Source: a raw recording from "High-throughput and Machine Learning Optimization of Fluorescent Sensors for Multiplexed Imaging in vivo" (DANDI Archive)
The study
The project optimizes fluorescent sensors and asks how well they report neuronal activity in vivo. Neurons in the primary visual cortex of living mice expressed one green (eGCaMP2+ or jGCaMP7s) or red (jRGECO1a or jRCaMP1b) calcium indicator. Several fields and depths per mouse were filmed by two-photon microscopy, during spontaneous activity (green sensors) or drifting gratings (red sensors).

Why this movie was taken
It is one recording of that collection, not chosen for what it shows, and may be uneventful. Mouse EG010 (90 days old, sex not recorded), eGCaMP2+ (brighter as calcium rises with firing), imaging site 1, field 2, 120 µm deep; no visual stimulus is listed. Left: fluorescence in gray, fixed contrast. Right: dF/F of the same field against each pixel's 25th percentile in this clip, from -6.4% (black) to +104.8% (white), smoothed, dim pixels damped; its fine flickering grain is noise. The 150 frames run from 0 to 59.6 s, 0.4 s apart, each averaging 12 raw frames (30 Hz), so faster changes are blurred. The clip is an excerpt (raw frames 7088-8887 of 9640). Motion and bleaching are not corrected; scale is not recorded; the picture may be rotated or mirrored.

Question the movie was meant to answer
Does eGCaMP2+ fluorescence change during spontaneous activity in this field, and if so where, when and by how much?

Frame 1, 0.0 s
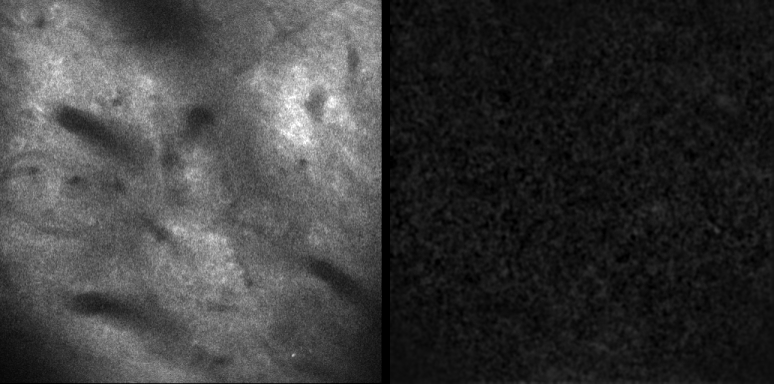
The tissue is superficial visual cortex of a living mouse, 120 µm down, near the border of layer 1 and layer 2/3 in most mice. At this depth the neuropil, a dense weave of dendrites, axons and their synapses, surrounds scattered cell bodies. When a neuron fires, voltage-gated channels admit calcium; eGCaMP2+ binds it and brightens, then dims as pumps and buffers clear the ion. Active somata should therefore flash individually, while many processes active together would brighten the neuropil as a diffuse wash. With no visual stimulus listed, any such change would reflect ongoing cortical activity, shaped by recurrent and long-range input and by arousal.

The indicator fills the neuropil diffusely, with brighter patches that may reflect uneven expression or depth as much as calcium. The dark elongated bands and spots are probably blood vessels, which carry no indicator and shade tissue beneath them; some small dark spots could instead be unlabelled cell bodies or nuclei. Few somata stand out.

The network looks quiet at this moment: dF/F sits close to each pixel's low reference throughout, and no cell or process rises clearly above the noise. Since raw frames are averaged over 0.4 s, single brief spikes could still be hidden.

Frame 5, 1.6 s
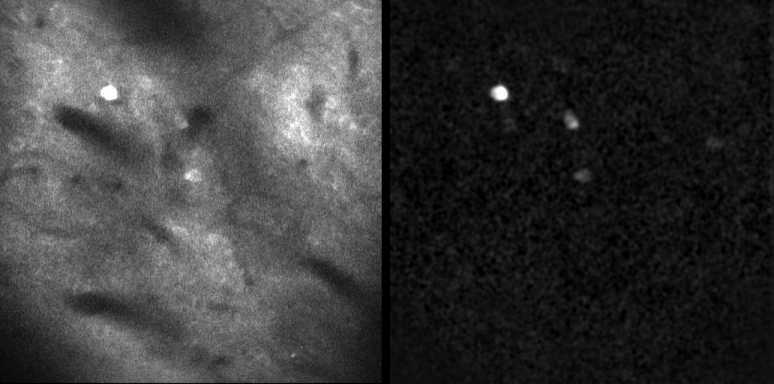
A brief bout of spontaneous activity sweeps through the local network and is already subsiding. At 0.4 s, a neuron in the bright neuropil patch lights up with its branching dendrites, several other somata brighten weakly, and the neuropil is already about 10% dF/F up across the field. By 0.8 s this first neuron has lost nearly half its signal, the neuropil peaks near 12%, and other somata flare. The strongest, beside an elongated vessel, exceeds about 105% with thin dendrites, probably from a burst of spikes; a central soma almost matches it. Another joins beside a dark vessel-like spot by 1.2 s. This staggered recruitment suggests shared input or an arousal change, but cannot establish that one cell drove another.

By 1.6 s the neuropil and dendrites are back near baseline while these three somata still glow, two of them dimming. Thin processes probably clear calcium faster because of their high surface-to-volume ratio, though continued firing could also sustain the brightest soma. These cells were barely distinguishable at rest, so the sparse somata noted earlier reflected mainly silence, not absence.

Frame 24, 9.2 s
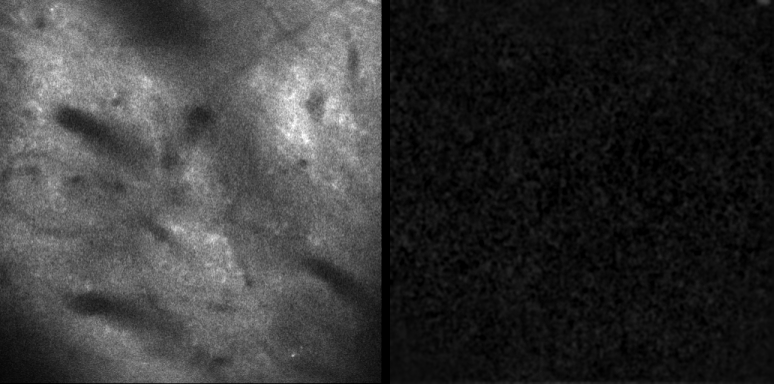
The population bout ends, and the network settles into quiet broken by isolated firing of single cells. The three glowing somata are near baseline by 2.8 s, with only a trace left in the brightest. Its strong firing therefore probably stopped around 1.6 s, letting pumps and buffers clear the calcium and eGCaMP2+ release it within about a second.

A different soma glows weakly near the lower vessels at 4.0 s. At 5.2 s the neuropil lifts by only about 4% dF/F with a few faint somata, a weak shared event that recruits no cell strongly. At 6.8 s a neuron close to the dark oblique vessel flares, probably from a short burst of spikes, while a faint one appears on the opposite side of the field. Both are gone by 8.0 s. The neuropil stays flat around this flash, which suggests sparse firing without broad shared drive, although weak synaptic input could remain below detection.

A cell cut off at the corner of the field then fires, reaching about 60% at 8.4–8.8 s over flat neuropil. By 9.2 s only its trace remains and the field is almost silent.

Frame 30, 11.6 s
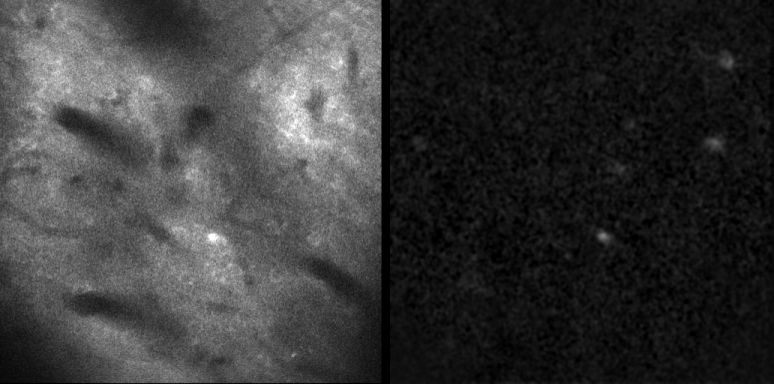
A second population bout sweeps the network and ends almost as fast as it began, so the silence before it was a pause between bouts. The field stays quiet through 10.4 s. At 10.8 s the neuropil rises slightly and a few somata begin to brighten, including one in the central neuropil patch. At 11.2 s that cell and two in and beside the brightest neuropil patch flare together, near the top of the dF/F scale at their brightest points. Several others brighten more weakly, amid raised neuropil and thin processes, some probably dendrites of the active cells.

Recruitment looks tighter than in the first bout, most cells peaking within one 0.4 s frame. That fits a brief shared drive, recurrent or arousal-related, though the source cannot be seen here.

By 11.6 s the neuropil and processes have returned to baseline, while the three strongest somata still glow, dimmer. This again fits slower calcium clearance in larger cell bodies, although some continued firing is possible.

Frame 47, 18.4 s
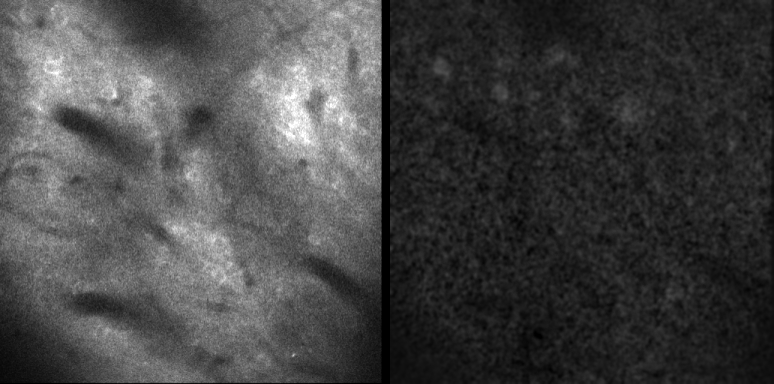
The network drops back into sparse single-cell firing, passes through one weak shared event, and then begins a third strong rise. The three glowing somata reach baseline by 12.8 s, so any continued firing was brief. A small spot flickers on the far side of the field at that time, and at 14.0 s the soma near the dark oblique vessel lights up weakly and alone. Its flat surroundings again suggest isolated firing.

At 16.4–16.8 s the neuropil lifts by about 5% dF/F and a few scattered somata glow weakly, one at the field's edge, before everything is flat again at 17.2 s. Broad input apparently arrived here without driving strong spiking.

At 18.4 s the neuropil rises by roughly 8% across the field while several somata brighten only weakly. Widespread synaptic or axonal activity probably dominates, with few local cells spiking strongly yet, perhaps driven by long-range or arousal-related input. A slight axial brain movement could contribute to this rise.

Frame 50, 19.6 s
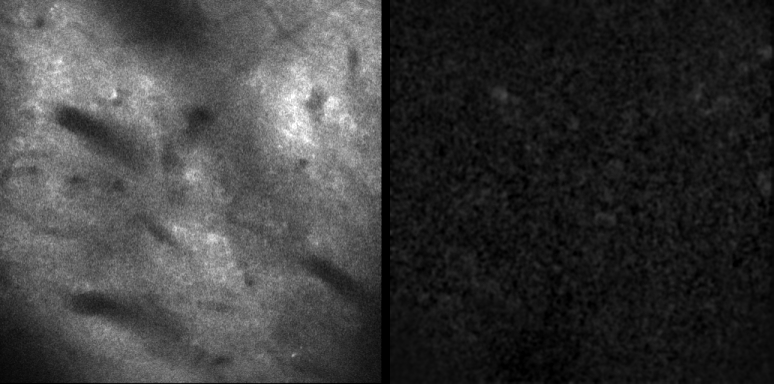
The rise at 18.4 s grows into a full population bout. At 18.8 s the neuropil climbs to about 17% dF/F, the highest so far, and several somata flare with it. The strongest, near the upper elongated vessel, approaches the top of the dF/F scale; others light up beside the dark vessel-like spot, in the central neuropil and at the field edge. The first two are the cells that flared strongly in the first bout, hinting that some neurons are recruited repeatedly. Short processes brighten beside some somata, probably their dendrites. The neuropil rise is also patchy, about 10% in some regions and 26% in others. Patchiness and such compact, cell-shaped signals argue against brain movement as the main cause.

At 19.2 s the neuropil has fallen by half, while the edge soma remains bright and a short process lights up late, alone, perhaps from a local dendritic or axonal event. By 19.6 s only a faint trace remains in the strongest soma, so spiking probably stopped soon after the peak, and calcium cleared within about 0.8 s.

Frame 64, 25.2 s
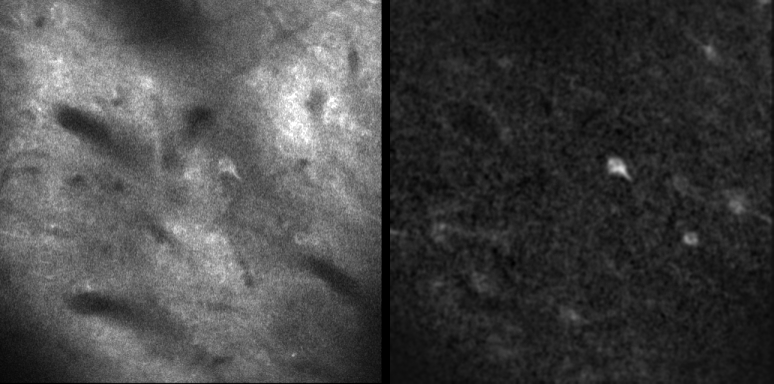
After the third bout the network returns to sparse firing, then enters a fourth bout. The field is silent at 20.4 s. At 21.6 s the soma beside the dark oblique vessel saturates the dF/F scale (above about 105%), probably from a spike burst, while the corner cell also brightens. The neuropil stays flat, so this is strong firing without visible broad drive. Only a trace remains by 22.4 s, again showing sub-second clearance. At 22.8 s the same soma fires again, more weakly, together with one at the edge of the large vessel and a few faint cells, over a slight neuropil lift of about 4%. The large-vessel soma stays bright at 23.2 s, and the field is quiet at 24.4 s.

At 24.8 s the neuropil rises, and a neuron beside the lower vessel lights up with its dendrites. By 25.2 s the neuropil is about 8% up and that cell is dimming. The strongest soma, near the centre, now shows a tapering process, probably a proximal dendrite sharing its calcium rise. Another is ring-shaped, consistent with indicator excluded from the nucleus. This mix fits shared input reaching cells at different times, with different cells leading than in the third bout.

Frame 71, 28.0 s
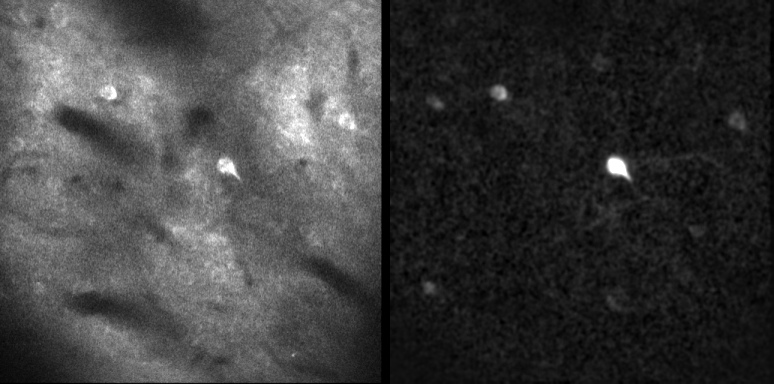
The fourth bout collapses, and within half a second a second wave, as strong in the neuropil, recruits a different set of neurons in succession. By 26.0 s the central neuron keeps only a trace and the field is almost silent. At 26.4–26.8 s the neuropil climbs back to about 8% dF/F, with somata brightening near the lower vessel, near the opposite edge and above the upper vessel. The cell beside the lower vessel saturates at 26.8 s, and one next to the large vessel flares.

At 27.2 s both still glow and the central neuron has rejoined, while the neuropil falls to about 3%; it lifts again to 6% at 27.6 s. At 28.0 s the early cells have mostly faded while the central neuron saturates (above about 105%), its proximal dendrite included, and the upper-vessel neuron of the first and third bouts also brightens. The central neuron's moderate signal at 27.2 and 27.6 s, then this jump, suggests repeated firing ending in a stronger burst. Faint thin processes brighten nearby, perhaps its own dendrites or axon. Successive recruitment could reflect shared input reaching cells at different times; it does not show that one drives another.

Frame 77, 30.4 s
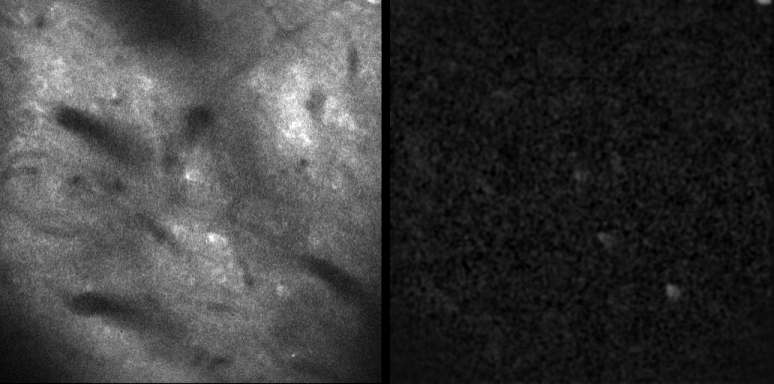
The staggered run of firing winds down cell by cell over neuropil that stays raised, until a further population event interrupts the decline. The central neuron's dendrite fades by 28.8 s, but its soma dims progressively and leaves only a faint trace at 29.6 s, about 1.6 s after its peak. Its burst probably left a larger calcium load for pumps and buffers to clear, or a few spikes continued. The sub-second clearance seen earlier therefore does not apply to every event.

The neuropil holds near 5% dF/F from 28.8 to 29.6 s, so background input persists. The cell cut off at the corner of the field stays bright from 28.8 to 30.0 s; the tissue hardly shifts sideways, so repeated firing is the likelier cause. A soma at the large vessel's edge flares weakly at 29.2 s and is gone in the next frame.

At 30.0 s the neuropil rises to about 9% across the field, higher than at 25.2 s, yet only one soma, near the oblique vessel, flares strongly, with a weak response in a central cell. By 30.4 s the neuropil is near baseline and these cells are fading. Broad input and strong local spiking therefore do not scale together.

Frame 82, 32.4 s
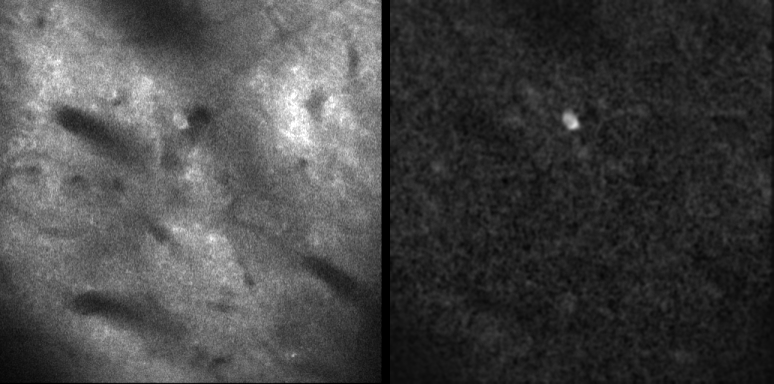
The network falls silent for about a second, then a new field-wide rise opens another population bout. The fading somata are at baseline by 30.8 s, when only a trace of the corner cell remains. From 31.2 to 32.0 s no soma or process rises above the noise, and the neuropil stays near baseline.

At 32.4 s the neuropil brightens by about 8% dF/F across the field within one 0.4 s frame. One soma beside the dark vessel-like spot flares strongly, probably from a spike burst, with only faint signals in a few other places. It is the cell that joined the first and third bouts, which strengthens the hint that some neurons are recruited repeatedly. Broad synaptic or axonal input with few local cells spiking fits, as at 18.4 s. A slight axial shift could add to the diffuse rise, but hardly explains so compact a flare.

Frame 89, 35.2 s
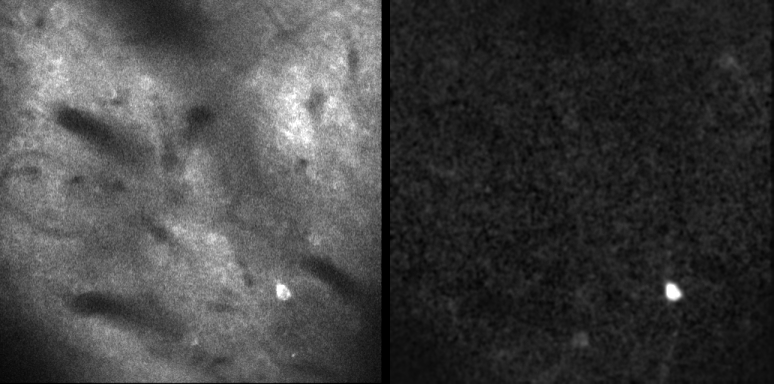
The population bout that began at 32.4 s peaks at 32.8 s, with neuropil about 11% dF/F up, and collapses within a second. The cell at the dark vessel-like spot is still bright, and a soma just beside the upper elongated vessel saturates (above about 105%) with a short process, probably a proximal dendrite. This is not the upper-vessel neuron of the first and third bouts, which stays dark here, but a neighbour closer to the vessel that had glowed only weakly before. A few cells below it and near the lower edge respond weakly. The dark-spot cell thus recurs with a changing partner, which fits shared input to a loose group better than a fixed pair.

By 33.2 s both are fading as calcium clears, and only a trace remains in the stronger one at 33.6 s. The field is silent at 34.4 and 34.8 s.

At 35.2 s the soma near the oblique vessel saturates within one frame, probably from a spike burst, while a cell near the lower edge brightens weakly. The neuropil lifts by about 6%, so this is firing within a mild shared event rather than isolated firing.

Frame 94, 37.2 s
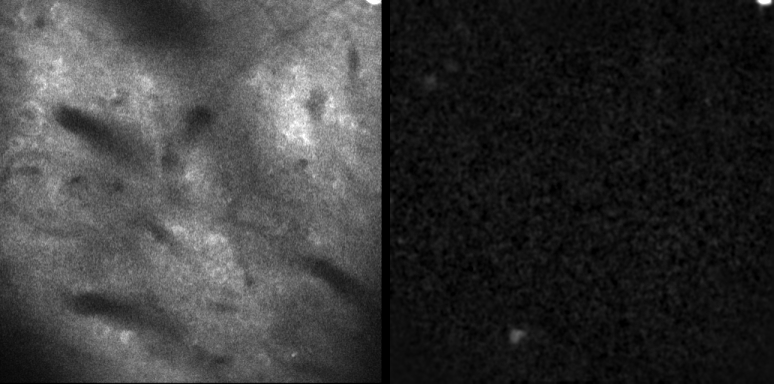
The neuropil lift at 35.2 s eases, then a second rise follows at 36.4 s while individual neurons fire strongly in staggered succession. The soma near the oblique vessel stays saturated through 35.6 s, then fades over about a second; a thin process beside it brightens late, at 36.4 s.

At 35.6 s a neuron near the end of the upper vessel lights up as a ring with dendrites. By 36.0 s it saturates (above about 105% dF/F) and several dendrites glow, probably because back-propagating spikes open calcium channels along them, while the neuropil is only about 3% up. The dendrites are dark again at 36.4 s, while the soma takes until 37.2 s to reach a trace, which supports faster clearance in thin processes. Its centre is no longer dimmer than its rim during decay, perhaps from slower nuclear calcium if some indicator enters there.

At 36.4 s the neuropil reaches about 8%, as high as in the bout at 25.2 s, and a soma below the lower vessel saturates; it is fading by 37.2 s. The corner cell fires from 36.4 s and saturates at 36.8 s, with branching processes nearby.

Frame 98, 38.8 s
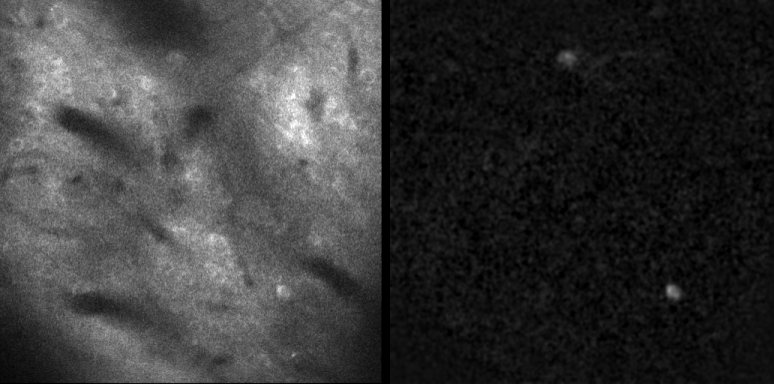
Another population bout sweeps the network and subsides within about a second, after a brief lull at 37.6 s when only traces of earlier firing remain, including a remnant of the corner cell's. At 38.0 s the neuropil rises by about 8% dF/F across the field. A ring-like soma in the lower central neuropil and the one near the oblique vessel brighten first.

By 38.4 s the central cell is already dimming, but the oblique-vessel cell saturates (above about 105%), probably from a spike burst, and a soma at the large vessel's edge flares. Thin processes and faint somata appear elsewhere over raised neuropil, fitting shared input that reaches cells at slightly different times. The upper-vessel and dark-spot neurons that flared together in the first and third bouts show no strong response, so their recruitment is not obligatory.

By 38.8 s the neuropil is back at baseline and the two strongest somata are fading. A faint thin process lingers near the large-vessel cell, possibly its dendrite.

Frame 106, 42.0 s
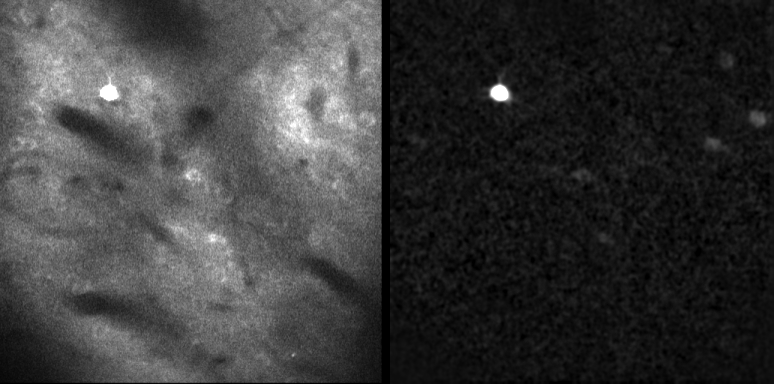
The network falls silent for over a second, then another population bout erupts, dominated by one neuron. The last two somata of the previous bout are nearly dark by 39.2 s, and no cell or process rises above the noise from 40.0 to 40.8 s.

By 41.6 s the neuropil has risen by about 12% dF/F across the field, and the upper-vessel neuron that flared in the first and third bouts saturates (above about 105%), with dendrites glowing in several directions. Back-propagating spikes from a strong burst probably carry calcium entry into them, though synaptic input could add. Its earlier companion at the dark vessel-like spot stays silent, so the two are not locked together. A soma beside the brightest neuropil patch responds strongly, others in the patch and a ring-shaped central cell more weakly, so a shared drive probably recruits neurons very unequally.

By 42.0 s the neuropil and most dendrites are near baseline, leaving a trace of one proximal dendrite, and the other somata are fading. The leading soma remains saturated, from a large calcium load or continued spiking; clipping hides any early decay.

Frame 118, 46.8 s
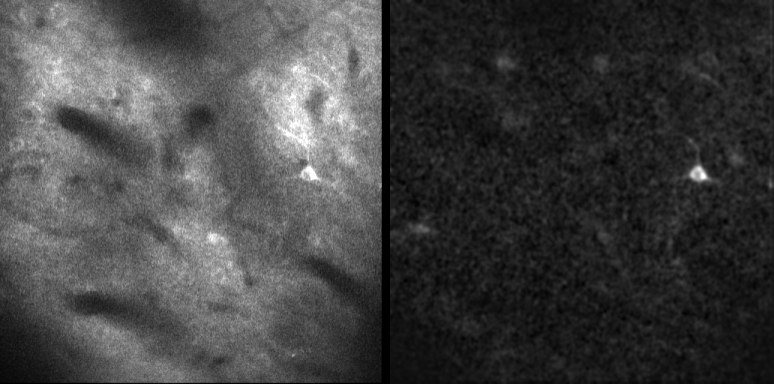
The bout at 41.6 s gives way to staggered single-cell firing and near silence, and then another bout opens. The upper-vessel neuron has dimmed well below saturation by 42.8 s and leaves a trace at 43.6 s, so its strong spiking probably stopped near 42.0 s and pumps and buffers cleared the load. The soma near the oblique vessel flares at 42.8 s, peaks at 43.2 s and is fading by 43.6 s, when another beyond the brightest neuropil patch begins to brighten. That cell saturates (above about 105% dF/F) at 44.0 s over nearly flat neuropil, with short dendrites, and is already halved at 44.4 s. In the same frame a faint body with several radiating processes appears near the centre, perhaps a neuron just out of the focal plane. At 45.6 s the neuropil lifts by about 4% and a short process glows in the patch, but no soma fires strongly.

By 46.8 s the neuropil is about 6% up, several somata glow weakly and thin processes appear. One neuron responds far more strongly: its triangular soma, with a dimmer centre and a dendrite rising into the neuropil patch, suggests a pyramidal cell with nuclear-excluded indicator. Again, a probable shared drive engages neurons unequally.

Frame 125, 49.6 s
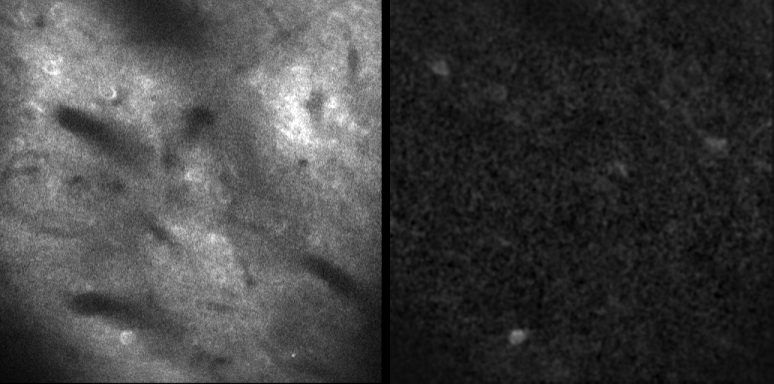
The bout at 46.8 s collapses almost at once, the network falls silent, and then a further bout begins. By 47.2 s the neuropil and the triangular neuron's dendrites are at baseline, while its soma has dimmed sharply to an evenly filled disc. It is gone by 47.6 s, so its burst probably ended near 46.8 s and calcium cleared within about 0.8 s. The loss of the darker centre during decay repeats the pattern at 36.4–37.2 s, again suggesting slower calcium decay in the nucleus, if some indicator enters it.

A soma near the large vessel, weakly active in the bout, glimmers again at 47.6 s. No cell rises clearly above noise from 48.0 to 49.2 s.

At 49.6 s the neuropil lifts by about 5% dF/F across the field. The soma below the lower vessel responds moderately and a few others weakly, one beside the brightest patch with a faint adjoining process, perhaps its dendrite. The triangular neuron stays dark, so probable shared drive again recruits a different subset.

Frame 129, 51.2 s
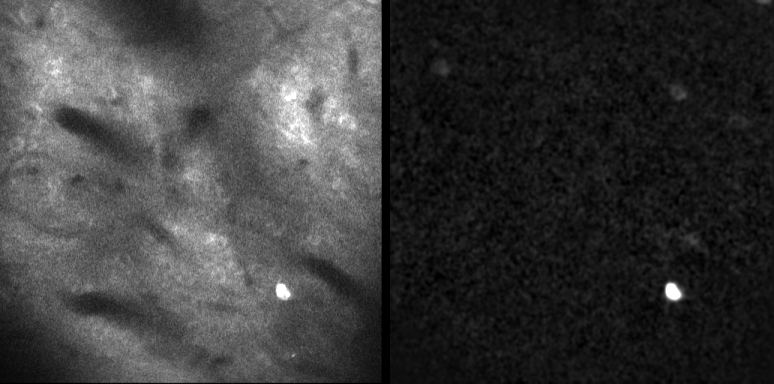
The bout at 49.6 s lasts barely one frame, and another follows within about a second, dominated by one neuron. By 50.0 s the neuropil is back at baseline and the soma below the lower vessel has left only a trace, so its moderate response cleared within about 0.4 s. At 50.4 s two somata brighten weakly, one of them just above the oblique vessel, as the neuropil begins to lift by about 4% dF/F.

At 50.8 s the neuropil reaches about 6% and the neuron beside that vessel, the one seen firing repeatedly since 6.8 s, jumps from baseline to saturation (above about 105%), with thin dendrites glowing in at least three directions, probably carrying back-propagating spikes from a strong burst. A soma in the brightest neuropil patch responds moderately and several others weakly, again fitting unequal recruitment by shared drive.

By 51.2 s the dendrites and neuropil are near baseline and the other somata are fading, while the leading soma stays saturated. As at 42.0 s, a large calcium load or continued spiking could explain this.

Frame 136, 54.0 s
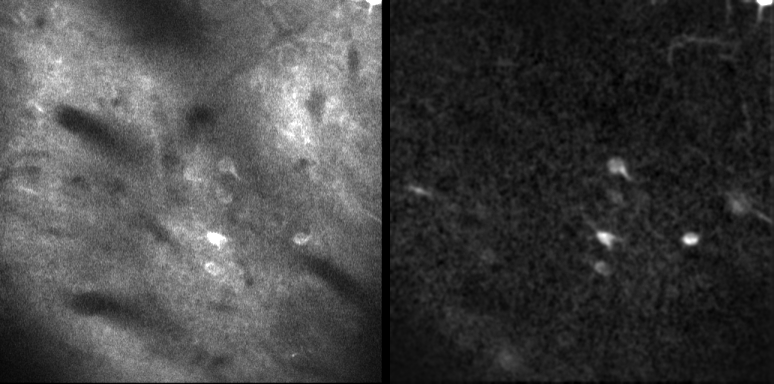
The bout at 50.8 s decays, the network falls silent, and a new bout recruits neurons in succession. The leading soma drops below saturation at 51.6 s and leaves only a trace at 52.0 s, so its strong spiking probably ended near 51.2 s. Two other somata flicker weakly at 51.6 s over nearly flat neuropil, and no cell rises above noise at 52.8 or 53.2 s.

At 53.6 s the neuropil lifts by about 5% dF/F and two ring-shaped somata in the central neuropil respond moderately. By 54.0 s the upper one is fading and the lower persists, while others flare: an angular central neuron with several short processes, prominent also at 11.2 s, a soma just above the oblique vessel, and the central neuron with the tapering proximal dendrite that fired at 25.2 and 28.0 s. Shared drive probably reaches these neighbours at different times or strengths.

The corner cell also saturates, and thin branches light up near it as they did around 36.8 s. That recurrence suggests some are its dendrites, carrying back-propagating spikes, though most connections are not visible.

